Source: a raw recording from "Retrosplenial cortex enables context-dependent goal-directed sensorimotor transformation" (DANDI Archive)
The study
Thirsty head-fixed mice learn to lick for water within 1 s of a 3 ms single-whisker deflection, but only during one of two background noises, alternating every 20 trials; licking after a 10 ms tone is always rewarded. The authors ask how context changes cortical activity from sensation to movement.

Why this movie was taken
One of many sessions in calcium-indicator or calcium-insensitive control mice. Awake mouse PB178, left dorsal cortex through the cleared skull, widefield jRGECO1a (line inferred): brighter means more population calcium, but blood volume also alters brightness (uncorrected); single cells are not resolved. One dF/F panel, each pixel's 25th percentile subtracted, -5.6% (black) to +10.8% (white). Anterior right, lateral up, midline along the bottom; top right corner is outside the brain. Approximate positions (x, y %): whisker S1 (36,42), whisker S2 (34,26), auditory (26,18), tongue/jaw S1 (61,41), tongue/jaw M1 (74,52), anterolateral motor (80,66), whisker M1/M2 (70,81), retrosplenial (43,90). Excerpt 0-29.85 s, about 0.15 s per frame (15 raw frames averaged), smoothed; pixels 27.8 µm. Pink noise (whisker unrewarded): whisker 2.9 s, no lick response; tone 14.1 s, first lick ~14.4 s, water; whisker 22.9 s, no lick response. Other movements unlisted.

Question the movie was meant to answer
Does cortical fluorescence change around whisker deflections, the tone and licking in this context, and if so where and when?

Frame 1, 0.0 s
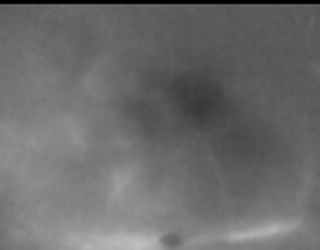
The mouse's left dorsal cortex is being filmed between trials, 2.9 s before the first whisker deflection, and its orofacial areas are relatively quiet. Excitatory and inhibitory neurons in each area exchange signals through local and long-range axons. When many spike together, calcium enters and jRGECO1a brightens, so each pixel sums thousands of cell bodies, dendrites and axons. From other work, a whisker deflection travels through brainstem and thalamus to whisker S1 and S2, then to whisker motor cortex; a tone reaches auditory cortex; and licking engages tongue/jaw S1 and M1 with anterolateral motor cortex. The experiment asks how far a whisker signal spreads when pink noise makes it worthless, compared with a tone that always earns water.

Tongue/jaw S1 is the dimmest area, apparently below its own low baseline, with weaker troughs in tongue/jaw M1 and along the anterior edge of whisker S1. This fits a mouse that is probably not licking, although a recent rise in blood volume could also darken these areas. Posterior cortex and the retrosplenial border are moderately brighter, suggesting ongoing spontaneous or arousal-related activity. The narrow bright streak along the anterior midline follows a vessel-like course, so it probably reflects blood rather than neurons.

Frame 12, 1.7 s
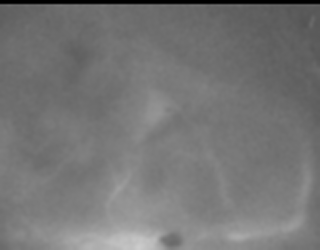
The cortex passes through a bout of spontaneous activity before any stimulus, and its orofacial areas leave their quiet state. Tongue/jaw S1 loses most of its trough within 0.3 s, becomes a slightly bright patch from about 0.6 to 1.1 s, then blends back into its surroundings. Tongue/jaw M1 recovers more slowly. This quick rebound weakens the earlier blood-volume explanation and fits renewed spiking with calcium entry, perhaps driven by small mouth or face movements, although none are listed.

By 1.7 s a small population between whisker S1 and tongue/jaw S1 has brightened, possibly in a neighbouring forelimb or whisker representation, while posterior cortex has dimmed. Activity is thus being redistributed among sensory areas, giving the coming whisker response a fluctuating baseline.

The anterior midline streak vanishes within 0.3 s and later returns with a lateral arm, so slight brain or vessel motion probably contributes, rather than slow blood-volume change alone.

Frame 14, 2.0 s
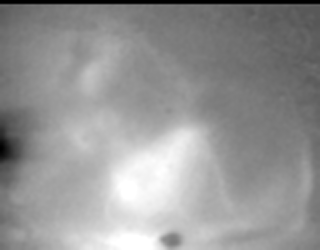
The cortex launches a strong burst about 1.1 s before the whisker deflection, centred on somatosensory cortex medial to whisker S1, probably the limb and trunk representations. Between 1.7 and 1.8 s a wedge there brightens from its posteromedial end to near tongue/jaw S1. By 2.0 s it is much brighter, while tongue/jaw S1 itself barely changes. The simplest guess is an unlisted body or limb movement, with touch and muscle afferents exciting these neurons through thalamus and motor commands adding to it.

A patch near whisker S2 and auditory cortex brightens in step, perhaps through S1–S2 connections, and retrosplenial cortex strengthens. Anterior lateral cortex stays comparatively quiet, so this is not a uniform arousal rise. The rapid, patterned onset favours calcium over slow blood-volume change.

A deep dark spot appears abruptly at the posterior edge, and the anterior midline streak turns dark. Both suit brain motion or brief obstruction better than neural silencing, and would fit body movement.

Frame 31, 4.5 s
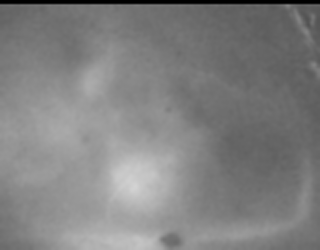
The movement-like burst peaks and then only partly subsides, and no clear whisker-evoked rise stands out. By 2.4 s posterior and retrosplenial cortex have joined limb/trunk cortex, and medial frontal cortex near whisker M1/M2 brightens too. A compact focus also appears in whisker S1 from 2.25 s, about 0.6 s before the listed deflection. Self-generated whisking or touch could drive it through thalamus; a stimulus-timing offset would be the alternative.

At 2.9 s that focus has nearly gone, and whisker S1 does not rise afterwards: it reads 5.2% at 2.85 s, 5.1% at 3.0 s and 4.0% at 3.15 s. In another session of this mouse a deflection lifted it by about 2.5% within one frame, so a response that large is absent, although a smaller one could be masked by the falling baseline.

The anterolateral end of limb/trunk cortex loses nearly half its signal by 3.15 s. Its posteromedial core, perhaps hindlimb or trunk, stays near 8–10% until about 4.2 s, with the strip near whisker S2 also lingering. This outlasts jRGECO1a's half-decay of about 0.39 s in vivo (PMC4846379), so continued firing or blood volume is a likelier support than leftover indicator signal. Tongue/jaw M1 ends dim, consistent with the absence of licking. The posterior dark spot has vanished by 2.25 s, supporting brief motion or obstruction.

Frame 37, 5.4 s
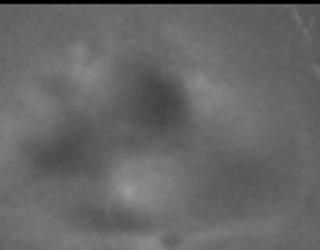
The cortex leaves its post-movement state and falls into a lower, patchier pattern of spontaneous activity, with no listed stimulus to drive it. Between 4.35 and 4.8 s the posteromedial core of limb/trunk cortex loses half of its lingering glow and the anterolateral part nearly all of it, a drop fast enough to favour residual firing over blood volume, which I had left open. Posterior cortex, probably visual and association areas, brightens briefly at 4.7–4.8 s and then fades.

Populations between whisker S1 and tongue/jaw S1 brighten at about 4.8 s, and tongue/jaw S1 then takes over, peaking near 5.3 s before weakening. Tongue/jaw M1 rises with it, from about 1.0 to 2.2%, so the sensory and motor jaw areas are engaged together, perhaps by facial touch or a small jaw movement. Anterolateral motor cortex shows no matching rise, so a licking command seems unlikely.

By 5.4 s, troughs deepen between whisker S1 and tongue/jaw S1, in posterior cortex and near retrosplenial cortex, while a small limb/trunk focus reappears. Local neurons probably stopped firing together, perhaps through withdrawn excitation or recruited inhibition, letting calcium fall; such patchy timing fits local network states better than blood alone.

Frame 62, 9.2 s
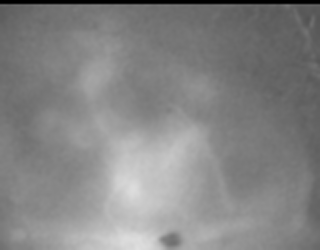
The cortex alternates between orofacial flares and quiet, then shifts into a second movement-like episode, five seconds before the tone. A pause deepens between whisker S1 and tongue/jaw S1 by 5.7–5.9 s. Tongue/jaw S1 then flares at 6.3, 7.35 and 7.95 s, reaching about 2.5–3.7%, and falls back to or below its baseline between flares, at 6.75 and 7.5 s. Tongue/jaw M1 rises and falls with it, more weakly. Small repeated jaw or tongue movements could engage this sensory–motor loop, though none are listed and anterolateral motor cortex changes much less.

At 8.25–8.4 s limb/trunk cortex fires a brief burst to nearly 8%, from the same small posteromedial focus seen at 5.4 s, with the strip near whisker S2 and retrosplenial cortex brightening at once. It halves by 8.7 s, and tongue/jaw S1 flares again at 8.85 s.

By 9.2 s limb/trunk cortex re-ignites and its activity spreads anterolaterally, again with retrosplenial cortex and the strip. This repeats the 2.0 s pattern without a listed stimulus, strengthening the idea of self-generated body movement driving limb afferents and motor feedback. Posterior cortex also rises more weakly, perhaps through arousal. The focal, sub-second onset favours calcium, although blood volume may add to the broad glow.

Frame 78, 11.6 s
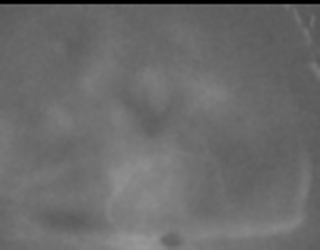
Limb/trunk cortex fires two movement-like bursts about 1.4 s apart, then falls back toward its baseline more than two seconds before the tone. The first peaks at about 9.5–9.7 s, reaching the display ceiling, and wanes to less than half by 10.6 s. The second starts at 10.8 s and reaches a weaker peak near 11.0 s, weighted more toward its anterolateral end. Repeated limb movements or steps could drive this through alternating afferent and motor signals, with the shift perhaps reflecting more forelimb involvement. A dark spot flickers at the posterior rim at 9.3–9.45 s as the first burst climbs, which suits brain motion or obstruction during body movement.

The strip near whisker S2 rises and falls with both bursts, supporting limb S1–S2 coupling more than sound-driven activity. Whisker S1 stays much dimmer, so whisking alone is an unlikely driver.

By 11.6 s limb/trunk cortex has lost most of its signal within half a second, which fits firing stopping and calcium being cleared. Increased blood absorption after the bursts may deepen the broader dimming. A faint orofacial patch remains near tongue/jaw S1, without clear anterolateral motor recruitment.

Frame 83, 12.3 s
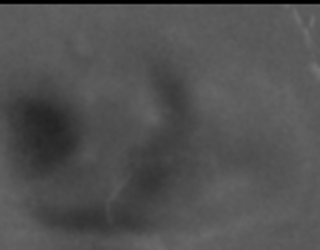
The cortex sinks into a deep, patchy lull two seconds before the tone. An arc through lateral tongue/jaw S1, reaching the anterior edge of whisker S1, holds at about 2.4% until 12.0 s while the areas around it fade, then goes too by 12.3 s. Continued jaw or face input, or spontaneous activity, could keep these neurons firing longest; tongue/jaw M1 also keeps a weaker signal until about 12.2 s.

Posterior cortex, probably visual, darkens sharply between 11.8 and 12.0 s and stays low, together with a band along retrosplenial cortex. Meanwhile a trough bordering whisker S1 deepens and shifts toward tongue/jaw S1, and limb/trunk cortex joins by 12.3 s. Neurons within each patch probably stop firing together, as in the synchronized pauses known from quiet wakefulness, through reduced thalamic drive or recruited inhibition.

The onset is too abrupt for blood volume alone, though blood may deepen the wider dimming. A vessel near limb cortex holds its position, arguing against large brain motion. This posterior trough lies well inside visual cortex and lasts, unlike the brief dark spots at the posterior rim during movement-like bursts, so the two probably have different causes.

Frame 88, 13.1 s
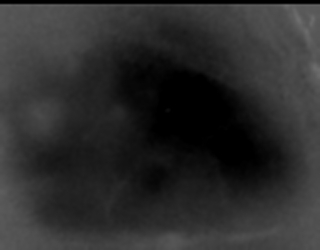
The cortex's lull moves forward and deepens: tongue/jaw S1 and M1 fall silent together about a second before the tone. The pause starts at the anterior border of whisker S1. Between 12.3 and 12.45 s tongue/jaw S1 and M1 both drop about 3% in one step, hold there until 12.75 s, then drop again and merge into a trough at the display floor by 13.1 s, so its true depth is unknown. Reciprocal S1–M1 axons and shared thalamic input probably couple these populations, so losing excitation in one weakens the other. A mouse holding its jaw and tongue still would fit, but stillness is not verified.

Posterior cortex is partly out of step: its trough is deepest at 12.45 s and about half recovers by 12.75 s, but it darkens again by 13.1 s apart from a small brighter patch. Such staggered timing favours local network pauses, although rising blood volume may add to the wider dimming that reaches limb/trunk and retrosplenial cortex. Any tone or lick response may thus begin from an unusually low orofacial baseline.

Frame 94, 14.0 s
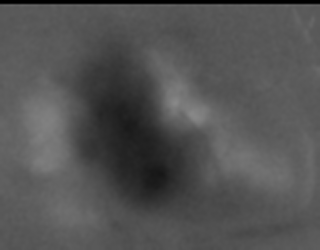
The cortex ends its deep lull just before the tone, and its orofacial areas restart first. Posterior cortex, probably visual, falls silent again around 13.3 s, so its earlier recovery was short-lived. It rebounds within 0.2 s and is brighter than its surroundings by 13.8 s. The anterior trough instead spreads over limb/trunk cortex, reaching its widest at 13.7 s.

At 13.8 s, neurons at the anterior border of whisker S1 reactivate, along with a weaker frontal focus near tongue/jaw M1 and anterolateral motor cortex. By 14.0 s these join in a band through tongue/jaw S1, while whisker S1 and limb/trunk cortex stay low. Linked sensory and motor populations probably rebounded together through shared thalamic input and reciprocal axons, perhaps with a small jaw movement.

Because this starts about 0.3 s before the listed tone, it is unlikely to be tone-evoked; auditory cortex shows no focal rise. Spontaneous rebound is simpler than anticipation. The tone therefore meets a rising orofacial baseline, not the low one I predicted.

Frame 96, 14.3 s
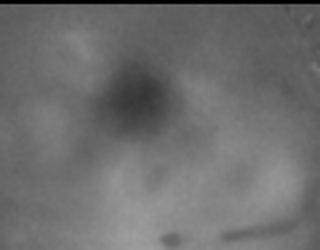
The cortex begins its tone response, and activity rises together in auditory, medial and frontal cortex before the first lick at about 14.4 s. Around the tone, limb/trunk cortex is already refilling from its medial side, so that recovery partly continues the earlier rebound. By 14.3 s a new focus brightens over auditory cortex, the site expected if auditory thalamus is relaying the tone, although weaker spontaneous foci flicker there at other times.

Over the same step, medial cortex from the retrosplenial border to whisker M1/M2 brightens broadly, and the frontal focus near anterolateral motor cortex strengthens. That could reflect arousal and motor preparation, with long-range axons recruiting the licking circuit, but frames this coarse cannot order these areas. A calcium-insensitive control mouse shows a similarly large, broad posterior and midline rise around its own tone and lick, so part of the medial rise may be blood or motion. The pre-tone focus bordering tongue/jaw S1 weakens, which fits tongue contact not having begun.

Whisker S1's anterior part stays in its trough, though less deeply, so the rise is not uniform. The midline vessels darken and the anterior lateral edge shifts, suggesting some brain movement as well.

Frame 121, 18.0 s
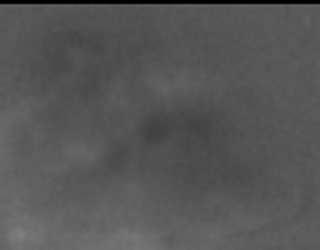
The cortex carries the tone response into licking, then its orofacial areas pause twice while medial activity lingers. Just after the first lick, at 14.55–14.7 s, tongue/jaw S1, tongue/jaw M1 and anterolateral motor cortex gain less than 1% together, while limb/trunk and medial cortex gain more, brightest at the retrosplenial border. This fits arousal and body movement plus some tongue and water contact, but tongue/jaw S1 is not selectively driven. Auditory cortex loses its focus over the same half second, consistent with a brief sensory response.

By 15.5 s most areas are fading. At 16.05–16.2 s a deep trough covers tongue/jaw S1 and M1, lifts at 16.35 s, and returns at 16.65 s before M1 recovers by 16.8 s and the trough contracts toward whisker S1. Reduced firing between or after licks could explain this; activity-driven blood inflow could darken the tissue too, and a calcium-insensitive control also dims broadly over orofacial cortex after licking, but such rapid on–off timing favours a neural contribution. Tongue/jaw M1 brightens at 17.1 s, and a focus at the anterior border of whisker S1 flashes at 17.55 and again at 17.85 s, with weaker tongue/jaw S1 activity, before all subside at 18.0 s.

The dark midline vessels fade by 18.0 s, consistent with movement or vessel dilation ending.

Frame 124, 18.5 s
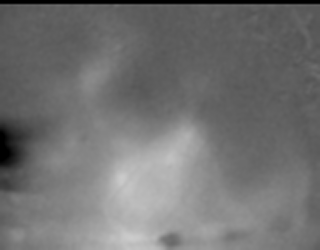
The cortex enters a third movement-like episode about four seconds after the first lick, and this time face areas lead. At 18.1 s, neurons at the anterior border of whisker S1 and in tongue/jaw S1 flash on as two foci while limb/trunk cortex only begins to brighten. By 18.3 s the border focus has given way to a trough, probably because input was brief and inhibition followed, and tongue/jaw S1 is fading. A twitch of the face or jaw, or a late lick, could start this sequence.

Limb/trunk cortex then climbs steeply to 18.5 s, from its posteromedial focus to an anterolateral tip, together with the strip near whisker S2 and retrosplenial cortex. The repeated pattern again suggests body movement engaging limb S1–S2 circuits, with arousal adding medially.

The dark spot at the posterior rim returns abruptly alongside darkened midline vessels and shifting anterior texture. It sits in the same place as at 1.8 and 9.3 s and again comes with the climb of a burst, so body movement with brain motion or obstruction explains it best.

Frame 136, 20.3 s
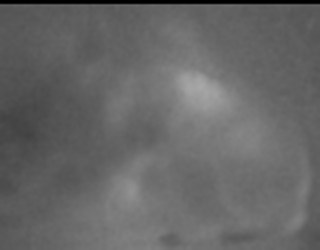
The cortex hands activity from limb/trunk areas to the orofacial network, as in the earlier slide from movement-like bursts into orofacial-weighted states. Limb/trunk cortex stays strong at 18.8 s, then its anterolateral part collapses by 19.1 s, leaving a posteromedial focus that brightens slightly at 19.35–19.5 s and fades slowly through 20.3 s. Most neurons there probably stop firing as movement ends, while a local group, perhaps hindlimb or trunk, keeps receiving input.

The strip between whisker S2 and auditory cortex follows that posteromedial focus: it stays up, re-brightens with it at 19.35–19.5 s, when auditory cortex joins briefly, and fades alongside it. This supports coupling between limb S1 and the strip, or one shared input to both.

At 19.6 s an arc brightens from whisker S1 to tongue/jaw S1. It then concentrates in tongue/jaw S1, strong from 20.0 s, as a weaker patch emerges in tongue/jaw M1. Jaw or tongue movement, possibly a late lick, could engage this reciprocal loop, but anterolateral motor cortex shows no focal rise. Posterior cortex dims meanwhile. The thin, curved anterior lines are probably vessels.

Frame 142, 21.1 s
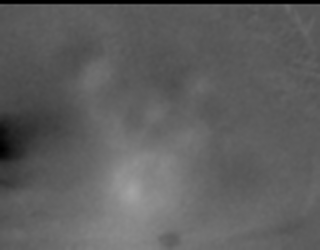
The cortex switches back from its orofacial state into the start of a fourth movement-like burst, about 1.8 s before the second whisker deflection. Tongue/jaw S1 stays strong until 20.6 s, then loses most of its signal by 20.9 s. Its neurons probably stop firing together; blood volume alone would change more slowly. As it fades, a focus stands out at the anterior border of whisker S1, then breaks into a faint chain of foci toward limb/trunk cortex. Brief face or whisker input could drive this, or spontaneous activity passing between neighbouring body maps.

Tongue/jaw S1 flickers back at 21.0 s, without tongue/jaw M1, which argues against a licking command. The posteromedial limb focus has been slightly brighter since 20.9 s; at 21.1 s it spreads abruptly, and the strip near whisker S2 and the retrosplenial border brighten in the same step, so the strip again moves with limb S1.

The posterior dark spot returns in the same step, again suiting body movement with brain motion; the milder dimming before it may be a local quiet state.

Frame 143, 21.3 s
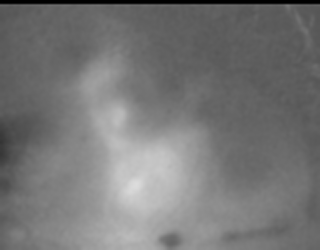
The cortex drives its fourth movement-like burst steeply upward, and whisker circuits now join the limb areas. Within one 0.15 s step, limb/trunk cortex brightens strongly around its posteromedial focus and extends anterolaterally, while a compact new focus lights up in whisker S1, where nothing similar stood out before. The whisker S2 strip strengthens, linking the two areas into a nearly continuous band. Self-generated whisking alongside body movement could excite S1 and S2 through thalamus, with their reciprocal axons reinforcing both.

This is about 1.6 s before the listed deflection. Because the 2.4 s burst held a similar focus, its recurrence favours whisking over the stimulus-timing offset I considered then.

Retrosplenial cortex and, more weakly, medial frontal cortex near whisker M1/M2 rise too, fitting arousal and whisker motor engagement. Tongue/jaw S1 and M1 barely change, so licking is an unlikely driver. The posterior dark spot shrinks as the midline vessels darken, suggesting continuing brain motion or vessel dilation.

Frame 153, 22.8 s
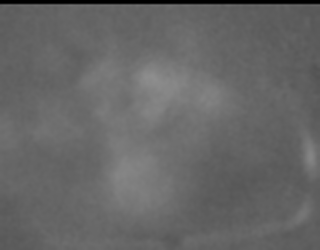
The cortex completes its fourth movement-like burst and hands activity back to face areas just before the whisker deflection. Limb/trunk cortex peaks at about 21.5 s, with a second, anterolateral focus beside the posteromedial one, perhaps as forelimb neurons join hindlimb or trunk neurons. The anterolateral part fades within half a second, and activity withdraws toward the posteromedial core, which is faint by 22.8 s. This smooth decline fits dwindling afferent and motor drive plus calcium clearance, with blood volume possibly adding.

The whisker S1 focus is nearly gone by 21.8 s, so its input was brief. The whisker S2 strip instead declines at about the same rate as the posteromedial limb core, both near two thirds of their peaks at 22.2 s, which fits shared limb-related drive. The broad medial glow has also faded, consistent with declining arousal.

From 22.1 s a small focus appears near tongue/jaw S1, and by 22.8 s an arc joins it to the anterior border of whisker S1. Because this builds before the listed 22.9 s deflection, it is probably spontaneous or face-movement activity and could be mistaken for a whisker response.

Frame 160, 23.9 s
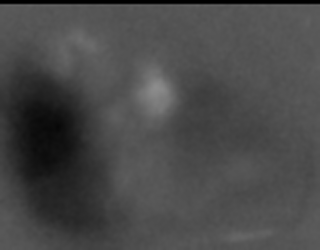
Whisker cortex gives no secure answer to this deflection, and frontal licking areas are not recruited. At the deflection, the arc's focus at the anterior border of whisker S1 fades. By 23.1 s a faint band stands out in whisker S1 and S2, where a thalamic volley and S1–S2 axons would act, but mainly because the surroundings are dimming: whisker S1 itself goes from 1.6 to 1.9%, against a rise of about 2.5% in one frame after a deflection in another session of this mouse. With the arc already active and shifting, a spontaneous change explains it as well. Tongue/jaw S1 persists to 23.4 s, then fades, while tongue/jaw M1, anterolateral motor and whisker M1/M2 show no focal rise, consistent with no lick.

Meanwhile posterior cortex, probably visual, dims slightly, drops sharply by 23.4 s, partly recovers, then nears the display floor by 23.9 s. Its neurons probably pause together, since the trough changes shape while limb/trunk cortex fades quietly. It lies inside the area, away from the rim where brief dark spots accompanied the movement-like bursts.

At 23.9 s a compact focus flashes at the anterior border of whisker S1, with a weaker one near auditory cortex. One second is late for a direct whisker volley, so spontaneous rebound or face movement is likelier.

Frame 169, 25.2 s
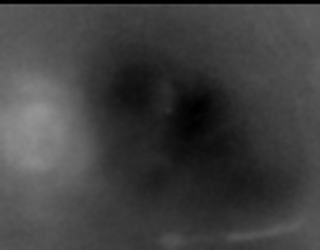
The cortex swaps its active and quiet regions about two seconds after the deflection, too late for a direct whisker response. Posterior cortex, probably visual, stays in its trough to 24.3 s, largely refills by 24.6 s, and then overshoots into a broad bright patch by 24.9–25.2 s. Neurons there probably rebound together after their pause, as in the slow down-up cycles known from quiet wakefulness. A rebound at the same site makes simple obstruction unlikely for this trough.

Face areas fire briefly in between. The whisker S1 border focus is nearly gone by 24.0 s, flickers at 24.15 s, re-ignites at 24.45–24.6 s, and is joined at 24.8 s by tongue/jaw S1, which goes dark by 24.9 s as activity shifts medially toward limb cortex. By 25.2 s whisker S1, tongue/jaw S1 and limb/trunk cortex merge into a deep trough reaching tongue/jaw M1. Lost shared excitation or recruited inhibition could explain this rapid collapse, with blood volume possibly deepening it.

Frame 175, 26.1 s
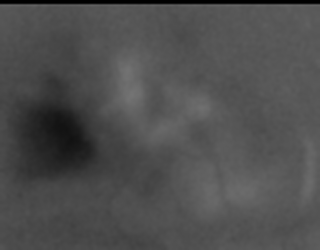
The cortex breaks its deep orofacial pause with a spontaneous whisker-area burst, 2.6 s after the deflection and so too late to be evoked directly. Tongue/jaw S1 and M1 sink to the display floor by 25.4 s. Within one step, whisker S1 ignites strongly, with an extension toward whisker S2, while the orofacial trough persists. Self-generated whisking could drive this through thalamus, or whisker S1 may simply rebound first.

By 25.6 s the burst has largely faded and the trough is filling. Activity reappears at 25.8 s as an arc around the anteromedial border of whisker S1, condenses there, then splits into weak foci near whisker S2 and tongue/jaw S1 by 26.1 s, suggesting input shifting between neighbouring body maps. A faint medial frontal patch near whisker M1/M2 emerges alongside.

Posterior cortex reverses its rebound: it falls by about 5% in one 0.15 s step at 25.5 s, then alternates between partial recovery and darkness, with low points at 25.8 and 26.1 s. Repeated synchronized pauses could explain this, but jRGECO1a's half-decay of about 0.39 s in vivo (PMC4846379) makes so steep a drop hard to reach by calcium clearance alone, so motion or blood may also contribute.

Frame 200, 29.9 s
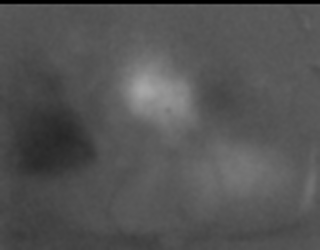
The cortex ends the excerpt in spontaneous activity that moves between neighbouring face and body maps, with no listed stimulus since 22.9 s. Posterior cortex rebounds by 26.7 s and stays moderately bright to about 29.1 s. Whisker S1 brightens at 26.7–27.0 s, then neurons at its anterior border take over, peak near 27.5 s and widen into one large patch reaching tongue/jaw S1 by 27.9 s. By 28.7 s activity is concentrated in tongue/jaw S1 and anterior whisker S1 is in a trough; at 28.8 s the orofacial and frontal areas drop together. At 29.3 s the whisker border reignites with adjoining limb cortex, and by 29.4 s only the limb part is left. Shifting facial or limb input, or local excitation followed by recruited inhibition, could drive these handovers.

After another brief lull at 29.55 s, anterior whisker S1 flares again at 29.9 s, with a weaker frontal patch between tongue/jaw M1 and whisker M1/M2. Tongue/jaw S1 is slightly dim, so whisking engaging an S1–M1 loop is likelier than licking.

Posterior cortex dims from 29.3 s, recovers at 29.7 s and sinks again at 29.9 s, into nearly the same triangular outline as at 26.1 s. With a small vessel holding position, this suits synchronized pauses within one area, probably primary visual cortex, and weakens the motion contribution I suggested at 26.1 s.

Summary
Dorsal cortex works here as linked body maps, in which local and long-range axons and thalamic loops let neighbouring populations fire, hand over activity and fall silent together. jRGECO1a reports their summed calcium, mixed with blood volume. In four episodes, limb/trunk cortex burst with the strip near whisker S2 and retrosplenial cortex (from 1.8 s, with a posteromedial core lasting to about 4.5 s; 9.2–11.1, after a brief burst at 8.3 s; 18.3–18.8; and 21.1–21.6 s), probably during unlisted movements. A whisker S1 focus joined the first and fourth. Between bursts, activity often moved to tongue/jaw S1, usually with tongue/jaw M1. Orofacial cortex fell to the display floor by 13.1 s and restarted at 13.8 s, before the tone. Around the tone (14.3 s), auditory, medial and frontal areas brightened together; after the first lick, orofacial areas rose by less than 1% at 14.55 s, then paused at 16.1 and 16.65 s. The last seconds alternated between whisker-border, limb and tongue/jaw activity, while posterior cortex repeatedly dimmed and rebounded.

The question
This movie answers partly. The tone and lick give the clearer result: by 14.3 s auditory cortex gains a focus while medial cortex and the area near anterolateral motor cortex brighten, peaking at 14.55–14.7 s, just after the first lick, without a selective tongue/jaw S1 response. Some frontal and orofacial recovery began at 13.8 s, so not all of it is evoked, and a calcium-insensitive control shows a similarly broad midline and posterior rise and orofacial dip around its tone and lick. Neither whisker deflection gives a secure response. The first (2.9 s) fell on a subsiding burst; after the second, whisker S1 rose only from 1.6 to 1.9%. Another session of this mouse shows a rise of about 2.5% in one frame after a deflection, so responses that large were absent here. No focal frontal rise followed, consistent with no lick. Two whisker trials, no rewarded context, uncorrected blood and unlisted movements prevent conclusions about context.

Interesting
1. The strip near whisker S2 follows the posteromedial limb core almost exactly (correlation 0.97, no detectable lead at 0.15 s), including a joint re-brightening at 19.35–19.5 s. It may be limb S2 driven from limb S1, or both may share movement-related input. Sure of the coupling, unsure of the cause; align unaveraged frames to limb and whisker video, then silence limb S1.

2. Posterior cortex darkens in two different ways. Brief spots at the posterior rim come with the climb of each of the four main bursts, probably from motion or obstruction. A larger patch inside visual cortex darkens and rebounds, repeating nearly the same triangular outline at 26.1 and 29.9 s; a similar patch appears in another session of this mouse and not in one calcium-insensitive control clip. Synchronized pauses in visual cortex are the likelier cause, but only moderately so; record spikes there with isosbestic imaging.

3. Whisker S1 lay in a deep trough as the tone arrived (14.3 s), while an orofacial arc was already active before the second deflection (22.8 s). Ongoing state may mask or mimic evoked responses. Fairly sure for this excerpt; sort many trials by pre-stimulus activity and include no-stimulus trials.

